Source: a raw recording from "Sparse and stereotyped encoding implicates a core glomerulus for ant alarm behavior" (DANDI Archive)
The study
The authors image odour-evoked calcium signals in the antennal lobe, the brain's first smell centre, of living clonal raider ants (Ooceraea biroi). They ask how alarm pheromones are represented across its glomeruli and how alike this is between individuals.

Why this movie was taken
It is one of many recordings in the one-sided alarm pheromone set, in which several ants receive alarm pheromones or a paraffin oil control; other recordings use general odorants. Nobody chose it for what it shows. A worker 92-99 days into adulthood expresses GCaMP6s in olfactory sensory neurons; their axons brighten as calcium rises. The alarm pheromone 4-methyl-3-heptanol (48%) is given from 2.3 to 7.3 s. Two-photon imaging of the right antennal lobe; up is lateral, right is anterior, though the picture may be rotated or mirrored. 40 volumes, about 1.2 s apart, 0 to 47.18 s; 0.385 µm per pixel. Left: fluorescence, maximum projection of 8 planes (35-140 µm deep), dim planes brightened. Right: largest dF/F among those planes against the first two volumes, black 0% or less to white +150%; falls are not shown. Sideways movement was corrected; depth drift and bleaching were not, so speckle, patches or bright edges can be artefacts. Projection hides depth.

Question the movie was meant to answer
Does fluorescence change around the odour, where and when, and can it be told from movement or drift?

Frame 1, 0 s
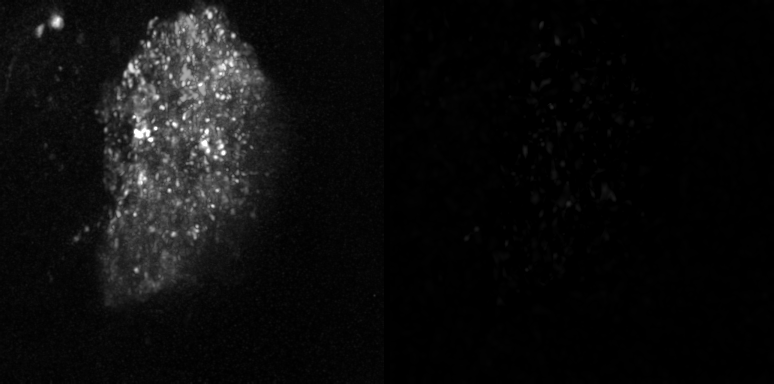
The olfactory sensory neurons of this worker are at rest, before any odour arrives. Their cell bodies sit in the antenna; what we see here is where their axons end in the right antennal lobe. In ants and other insects, neurons with the same receptor generally converge on one glomerulus, where they contact projection neurons and local interneurons, so an odour becomes a pattern of active glomeruli. Clonal raider ants have about 500, packed tightly enough that their borders blur together in this projection. Odour binding opens receptor channels, spikes travel down the axons, and calcium enters the terminals, where GCaMP6s brightens. The experiment asks which terminals 4-methyl-3-heptanol, an alarm pheromone, will recruit from 2.3 s: a few glomeruli or many.

For now the axonal neuropil fluoresces dimly and continuously, reflecting indicator amount plus resting calcium, and it stands out from the almost dark tissue around it. The scattered bright puncta are probably axon swellings or dense indicator, so their brightness alone does not mean activity. The dF/F map is nearly empty, with only faint specks inside the lobe. This volume helps define the baseline, so it must look quiet, and its specks, most likely noise or slight movement, cannot serve as the noise floor for a later response.

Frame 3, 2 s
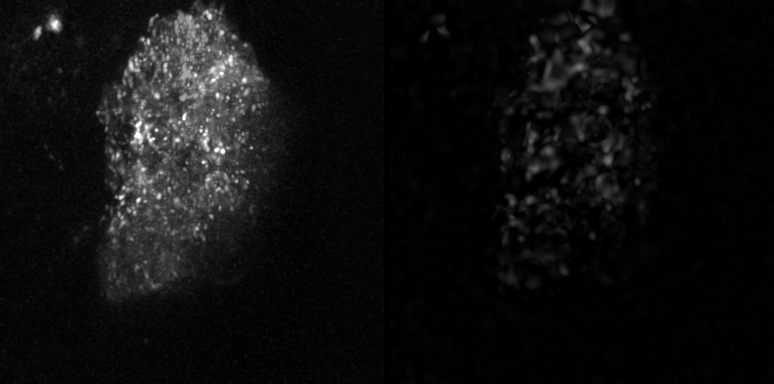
The brain has probably shifted in depth just as the odour is due, so this volume shows tissue movement more clearly than a sensory response. Weak, patchy dF/F has appeared across nearly the whole lobe since 1 s, but the axons themselves look rearranged: some bright puncta have faded, others have come into view, and the lower border sits slightly differently. The bright bodies outside the lobe also shift about a micrometre and give dF/F at their edges, which odour-driven calcium in the terminals would not explain. Part of the step is built into the map, since this is the first volume outside the baseline; the other recordings of this dataset that I compared step up here too, though all or nearly all less strongly.

This volume starts at about 2.4 s, barely after valve opening, and odour must still reach the antenna before receptors open and spikes arrive. An early calcium rise could be hidden here; a few rounded patches are roughly what a glomerulus might give, but none stands out. The movement might be the ant reacting to the valve switch, or chance.

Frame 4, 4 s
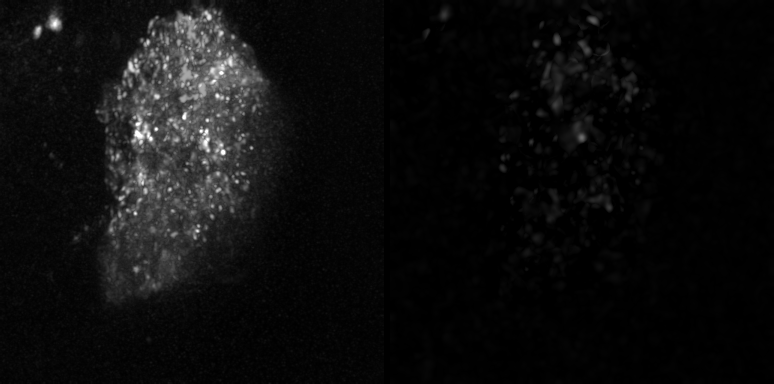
The lobe has probably moved part of the way back toward its baseline depth. About 1.3 s into the nominal odour period, the terminals show no broad calcium rise. The patchy dF/F across the lobe has fallen by more than half, while the bright bodies outside it keep most of theirs and remain displaced, so the tissue has not settled everywhere. A widespread response would be expected to strengthen while the odour continues, not fade, which supports the earlier reading of movement.

With that clutter reduced, one candidate remains: near the middle of the lobe, a small spot sits in a fainter, smooth patch about the size of a glomerulus. Axons sharing a receptor for 4-methyl-3-heptanol, with calcium starting to enter their terminals, could look like this. It is weak, though, and some signal was already near here at 2 s, so a punctum still displaced in depth could also explain the spot. Continued growth during the odour, in the same place, would favour a real response.

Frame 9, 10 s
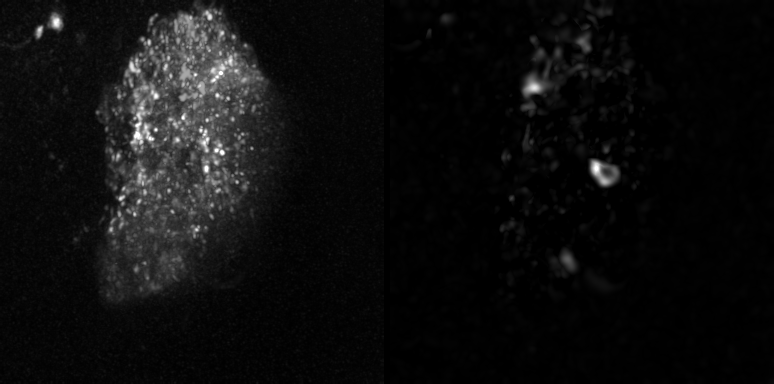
Calcium is now very probably rising in the sensory terminals of a single anterior glomerulus, and more weakly in a second near the medial end, while most of the lobe stays near its noise floor. The anterior site appears at about 8.5 s and more than doubles by 9.7 s; the medial one follows it. In two further recordings from this ant, one with 4-methyl-3-heptanol and one with the related 4-methyl-3-hexanol, both places brighten again, the anterior one with the same shape. A chance depth shift would hardly repeat that.

The anterior site forms a ring about 10-11 µm across. Honeybee sensory axons end mainly in a glomerulus's outer region (PMC4148592), so calcium there could leave a dim core.

A third bright site, at the lateral-posterior edge, is less trustworthy. It was already faintly present at 6 s, and the projected fluorescence there is no brighter than at rest, so a moving edge explains it at least as well.

The rise becomes clear only after the nominal end of the odour. Most of that delay is probably delivery: responses in four other recordings also start at about 6-8.5 s, and in a sister study the stimulus air was redirected with a 3 s delay and responses were measured in volumes 9-14 (PMC11265976). The candidate at 4 s vanished by 6 s and lay elsewhere, so it was probably movement.

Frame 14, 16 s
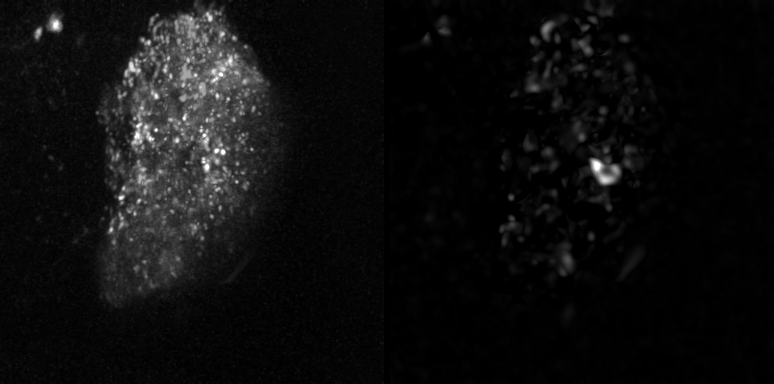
The anterior glomerulus still holds raised calcium in its sensory terminals at about 16 s, almost 9 s after the nominal valve closure. Its dF/F stays near its maximum from 10 to 16 s, while the ring opens into a crescent brightest at its posterior-lateral edge. GCaMP6s usually decays over one to a few seconds, so slow indicator kinetics alone would not explain this plateau. Lingering 4-methyl-3-heptanol or continued receptor firing probably does, since this glomerulus also stays bright in two further recordings from the same ant; depth shifts may add to it.

The medial site holds its weaker rise over the same period, as a second responding glomerulus would. The lateral-posterior site instead jumps from volume to volume, dipping at 11 s, peaking at 13 s and falling to a trace by 16 s, together with the lateral tip of the lobe; such flicker fits a moving edge better than calcium.

A crescent absent at 10 s appears at the extreme lateral edge from 11 s and is well developed by 13-15 s. It could be another glomerulus, but it does not appear in the ant's other two recordings, and a displaced rim is possible.

Weak dF/F spreads across the lobe around 13-15 s and partly subsides by 16 s, when a faint strand appears beyond the anterior-medial border. This is better explained by shifting tissue than by recruitment of many glomeruli.

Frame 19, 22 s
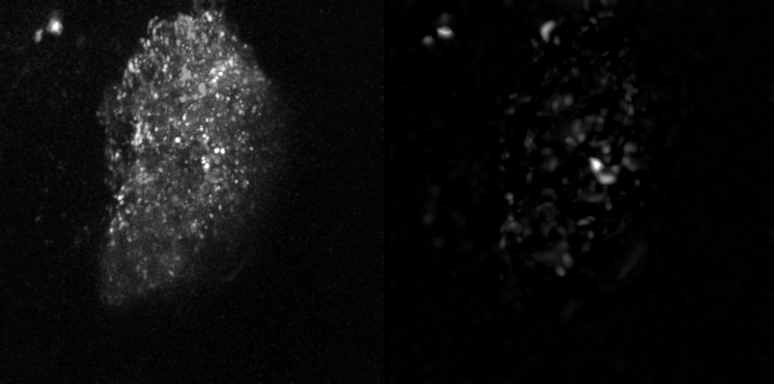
The anterior glomerulus keeps raised calcium in its sensory terminals, now nearly 15 s after the nominal valve closure. Its crescent holds place and shape through 21 s with only slight decay, then thins at 22 s, mostly along its anterior arm. That could be the start of recovery, but the bright bodies outside the lobe gain dF/F in the same volume, so a small depth shift could also have trimmed it.

So long a plateau needs continued calcium entry, from lingering odour or prolonged receptor firing. The crescent's brightest end lies near a cluster of bright puncta, so displacement may contribute. However, the crescent holds while the surrounding speckle waxes and wanes, and the same glomerulus remains bright at this time in this ant's second 4-methyl-3-heptanol recording, which makes displacement a poor main explanation.

The medial site declines slowly and changes outline. The crescent at the lateral edge stays almost level from 18 to 22 s and does not follow the flashes of the outside bodies. It may be a further glomerulus with a slow signal, or a rim that has stayed displaced. No new glomerulus clearly joins.

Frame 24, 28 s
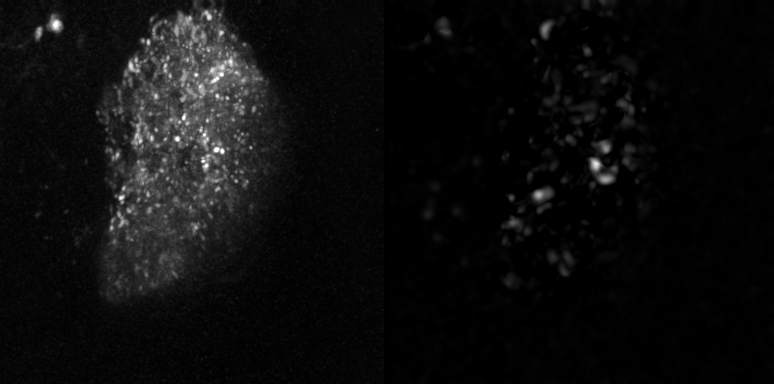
Calcium in the anterior glomerulus's terminals is now slowly falling, about 20 s after the nominal valve closure. Its crescent recovers a little at 23 s after the dip at 22 s, then weakens steadily, and by 28 s its dF/F is about 60% of its plateau. This smooth decline continues while speckle elsewhere comes and goes, as expected if odour is leaving the receptors or firing is winding down. The medial site falls in parallel, to less than half its peak. Displacement may still add to the remaining signal.

A second patch appears within a single volume at 25 s, posterior and medial to the crescent, and holds its place through 28 s. An onset some 18 s after the odour would suit spontaneous firing or a depth shift, yet a patch appears in the same place and the same volume in this ant's second 4-methyl-3-heptanol recording, and not in its 4-methyl-3-hexanol recording. Such a repeat makes random firing unlikely. A late, odour-linked response, or tissue that moves the same way in both trials, could explain it; this movie cannot separate them. A smaller patch also grows beside the crescent's lateral side.

The net-like dF/F across the lateral lobe at 24-27 s largely subsides by 28 s, so it is probably moving tissue rather than many glomeruli being recruited.

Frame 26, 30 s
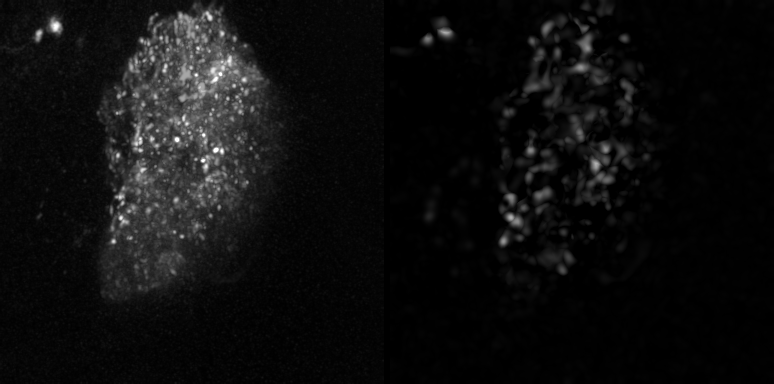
The brain has probably moved in depth again, and patchy dF/F from this movement now surrounds the fading calcium signal in the anterior terminals. It starts to spread at 29 s and reaches much of the lobe by 30 s, strongest along the posterior-medial border where bright puncta line the edge. The bright bodies outside the lobe gain dF/F in the same volume. Recruitment of many glomeruli more than 22 s after the valve closed would be a poorer explanation.

The anterior crescent dims to about half its plateau and breaks into fragments, and the posterior-medial patch also dims. The anterior loss continues the slow fall already under way, and this glomerulus also fades gradually in the ant's two other alarm-odour recordings, so calcium is probably falling in its terminals. The loss of shape, however, comes just as the tissue shifts, so movement may exaggerate it, and the exact pace of recovery is uncertain.

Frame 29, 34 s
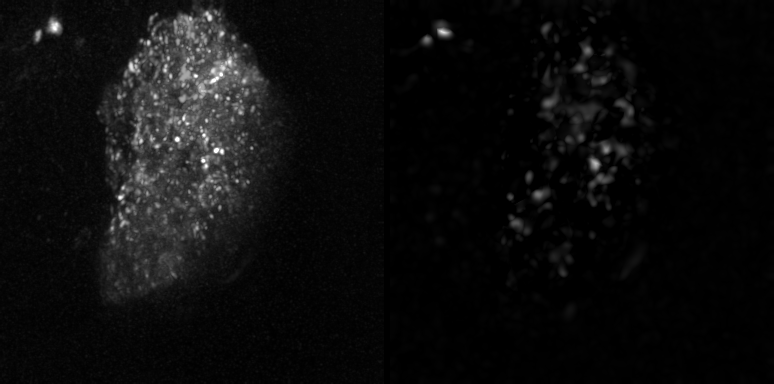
The brain is probably moving back and forth in depth rather than the lobe being recruited by odour. The widespread dF/F eases slightly at 31 s, returns at 33 s in nearly the 30 s pattern, then drops sharply by 34 s, mostly along the posterior-medial border. Tissue returning to an earlier position would repeat a pattern this closely; independent firing in many glomeruli would be less likely to. The brain has not regained its baseline position: the bright bodies outside the lobe keep strong dF/F, and the arc beyond the anterior-medial border grows clearer at 34 s.

The anterior site survives as a bright spot with a trail of fragments, not the earlier smooth crescent, and the posterior-medial patch also remains. The spot keeps the position of the crescent's brightest end and about half its peak dF/F, so calcium is probably still raised in these terminals, now nearly 27 s after valve closure, though declining. Neighbouring puncta that have shifted into view may add to it, so recovery can be followed only roughly.

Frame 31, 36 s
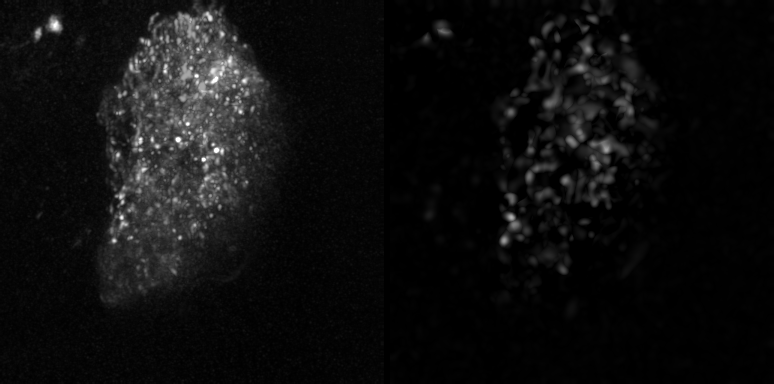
The brain has probably shifted into yet another position, so the terminals' calcium is again hard to read. Over 35-36 s, patchy dF/F spreads across most of the lobe, and a beaded row appears along the posterior border, where axons and puncta are also rearranged in the fluorescence. The strongest new dF/F lies on bright puncta at the posterior-medial edge, as expected if dense axons slide into the imaged planes. Recruitment of many glomeruli almost 29 s after the valve closed would explain this less well.

The bright bodies outside the lobe lose dF/F while the lobe gains it, so the two probably do not move as one rigid block, and quiet bodies alone cannot rule out movement inside the lobe.

The anterior spot weakens by 36 s to about a third of its peak and no longer stands out from surrounding fragments, while the posterior-medial patch also loses its outline. This continues their slow decline, so calcium is probably falling in the anterior terminals at least, but the simultaneous shift could also have carried bright puncta away.

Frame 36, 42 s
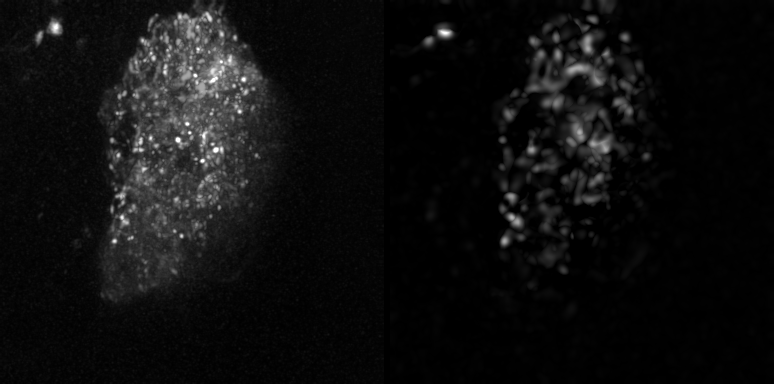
The anterior glomerulus's signal has now faded into the moving background, so its terminals have probably returned close to rest by about 40-42 s. At the place where the crescent was brightest, dF/F falls from about a third of its peak at 36 s to roughly a sixth. The fragments that stay bright nearby lie several micrometres away and strengthen, so they are not its remnant.

Across the rest of the lobe the brain has probably stayed displaced in depth, with further jumps between volumes, and no separable late odour response appears. The patchy dF/F and the beaded posterior row persist from 36 to 41 s in much the same pattern, as expected if dense axons remain shifted relative to baseline. The strand beyond the anterior-medial border fades at 40 s, returns at 41 s and weakens again by 42 s, which fits tissue slipping in and out of the imaged planes.

At 42 s a smooth, glomerulus-sized arc brightens abruptly in the lateral lobe and a central patch strengthens. Calcium entry into one glomerulus's outer terminals could look like this, but both places already gave dF/F at 2 s, before the odour could act, and the arc flares together with the lateral tip of the lobe, so movement is likelier. The bodies outside also flashed at 39 s with little change in the lobe, supporting uneven motion.

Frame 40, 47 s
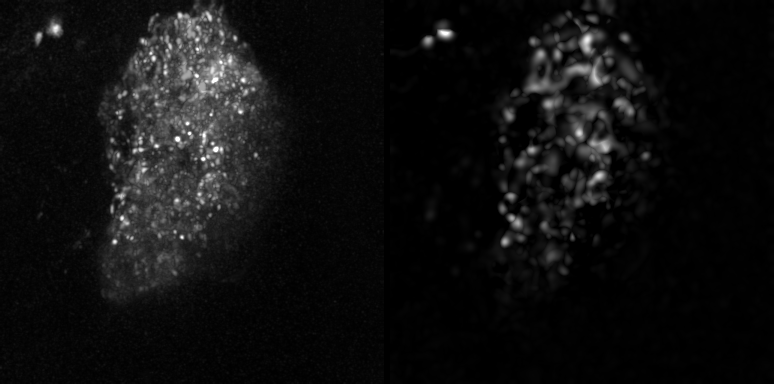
The anterior terminals have probably recovered by the end of the recording, although the brain is further from its baseline position than ever. Where the crescent was brightest, fluorescence is back to its resting level or slightly below by 44-47 s and dF/F is no higher than in the rest of the lobe. So their calcium seems to have fallen over roughly 30-35 s after the nominal valve closure, with movement blurring the exact time.

Patchy dF/F keeps nearly the same layout across the lobe from 42 to 47 s but strengthens, as expected if the tissue drifts further in one direction. The lateral arc weakens at 44-45 s, then brightens to 47 s along with a neighbouring crescent. The bodies outside the lobe dim at 45 s and are bright again at 47 s, but lag at 46 s. A recurring outline fits moving tissue better than one glomerulus firing repeatedly, although spontaneous activity remains possible. The central patch and the fragments beside the former crescent also stay bright. A broadly similar late pattern ends this ant's two other recordings, one with a different odour, so it probably reflects drift and not the pheromone.

The best evidence for a response remains the local rise at 8.5-9.7 s in few glomeruli. Its repeat in the same ant makes an odour response likely; without a paraffin oil trial, this movie alone cannot prove that 4-methyl-3-heptanol caused it.

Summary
In this ant, olfactory sensory neurons send axons from the antenna to glomeruli in the antennal lobe. Odour-driven spikes should let calcium into their terminals and brighten GCaMP6s. At rest the axons glowed dimly, with bright puncta. At 2 s, patchy dF/F across the lobe probably reflected brain movement; by 4 s it had fallen by more than half, with no broad response during the nominal odour period. At 8.5-9.7 s calcium very probably rose in one anterior glomerulus, seen as a ring about 10-11 µm across, and more weakly in a medial one. The ring became a crescent, stayed near its maximum until about 21 s, then declined, to roughly half by 30 s and close to rest by about 40-45 s. The medial site fell in parallel. A lateral-posterior site flickered with the lobe's edge and was probably movement. A lateral-edge crescent from 11 s and a posterior-medial patch from 25 s are unexplained. From 29 s, repeated depth shifts probably caused most of the widespread dF/F, which was strongest at the end.

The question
Yes for a few places, no for most of the lobe. The 10 s frame shows the best response: a compact anterior ring and a weaker medial site while most of the lobe stays dark. Both recur in the same places in two other recordings from this ant, with the same alarm odour and a related one, which movement would hardly copy. The start 6 s after nominal valve opening matches other recordings (about 6-8.5 s on the same clock) and a sister study with a 3 s delivery delay (PMC11265976), so it is probably not a slow neuron. Few responding glomeruli also fits that study. The 28 s frame shows the crescent declining. The 34 and 47 s frames show widespread patches that cannot be separated from drift; a broadly similar late pattern appears in the other two recordings. No paraffin oil trial was compared, so a response to air or solvent is not formally excluded.

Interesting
1. The anterior site forms a ring at 10 s. Honeybee sensory axons end mainly in a glomerulus's outer region (PMC4148592), so terminals here may occupy the rind and leave the core to other neurons. Fairly likely, because the ring recurs in two other recordings. Testing: view single planes, then stain axons and synapses in the same lobe.

2. The anterior signal outlasts nominal valve closure by more than 20 s, longer than GCaMP6s decay alone should allow, and fades slowly. Receptors may keep firing, or odour may linger. Moderate confidence, since slow decay is also seen in this ant's other recordings, though displacement may add to it. Testing: measure odour at the antenna, record from sensilla, and repeat with depth correction using a calcium-insensitive marker.

3. The posterior-medial patch switches on within one volume at 25 s, and does so in the same place and volume in this ant's second 4-methyl-3-heptanol recording, but not with 4-methyl-3-hexanol. It could be a late response of one glomerulus, an event in the odour delivery, or tissue moving alike in both trials. Low confidence in any of these. Testing: repeat with paraffin oil and with different odour durations, tracking the patch in single planes.

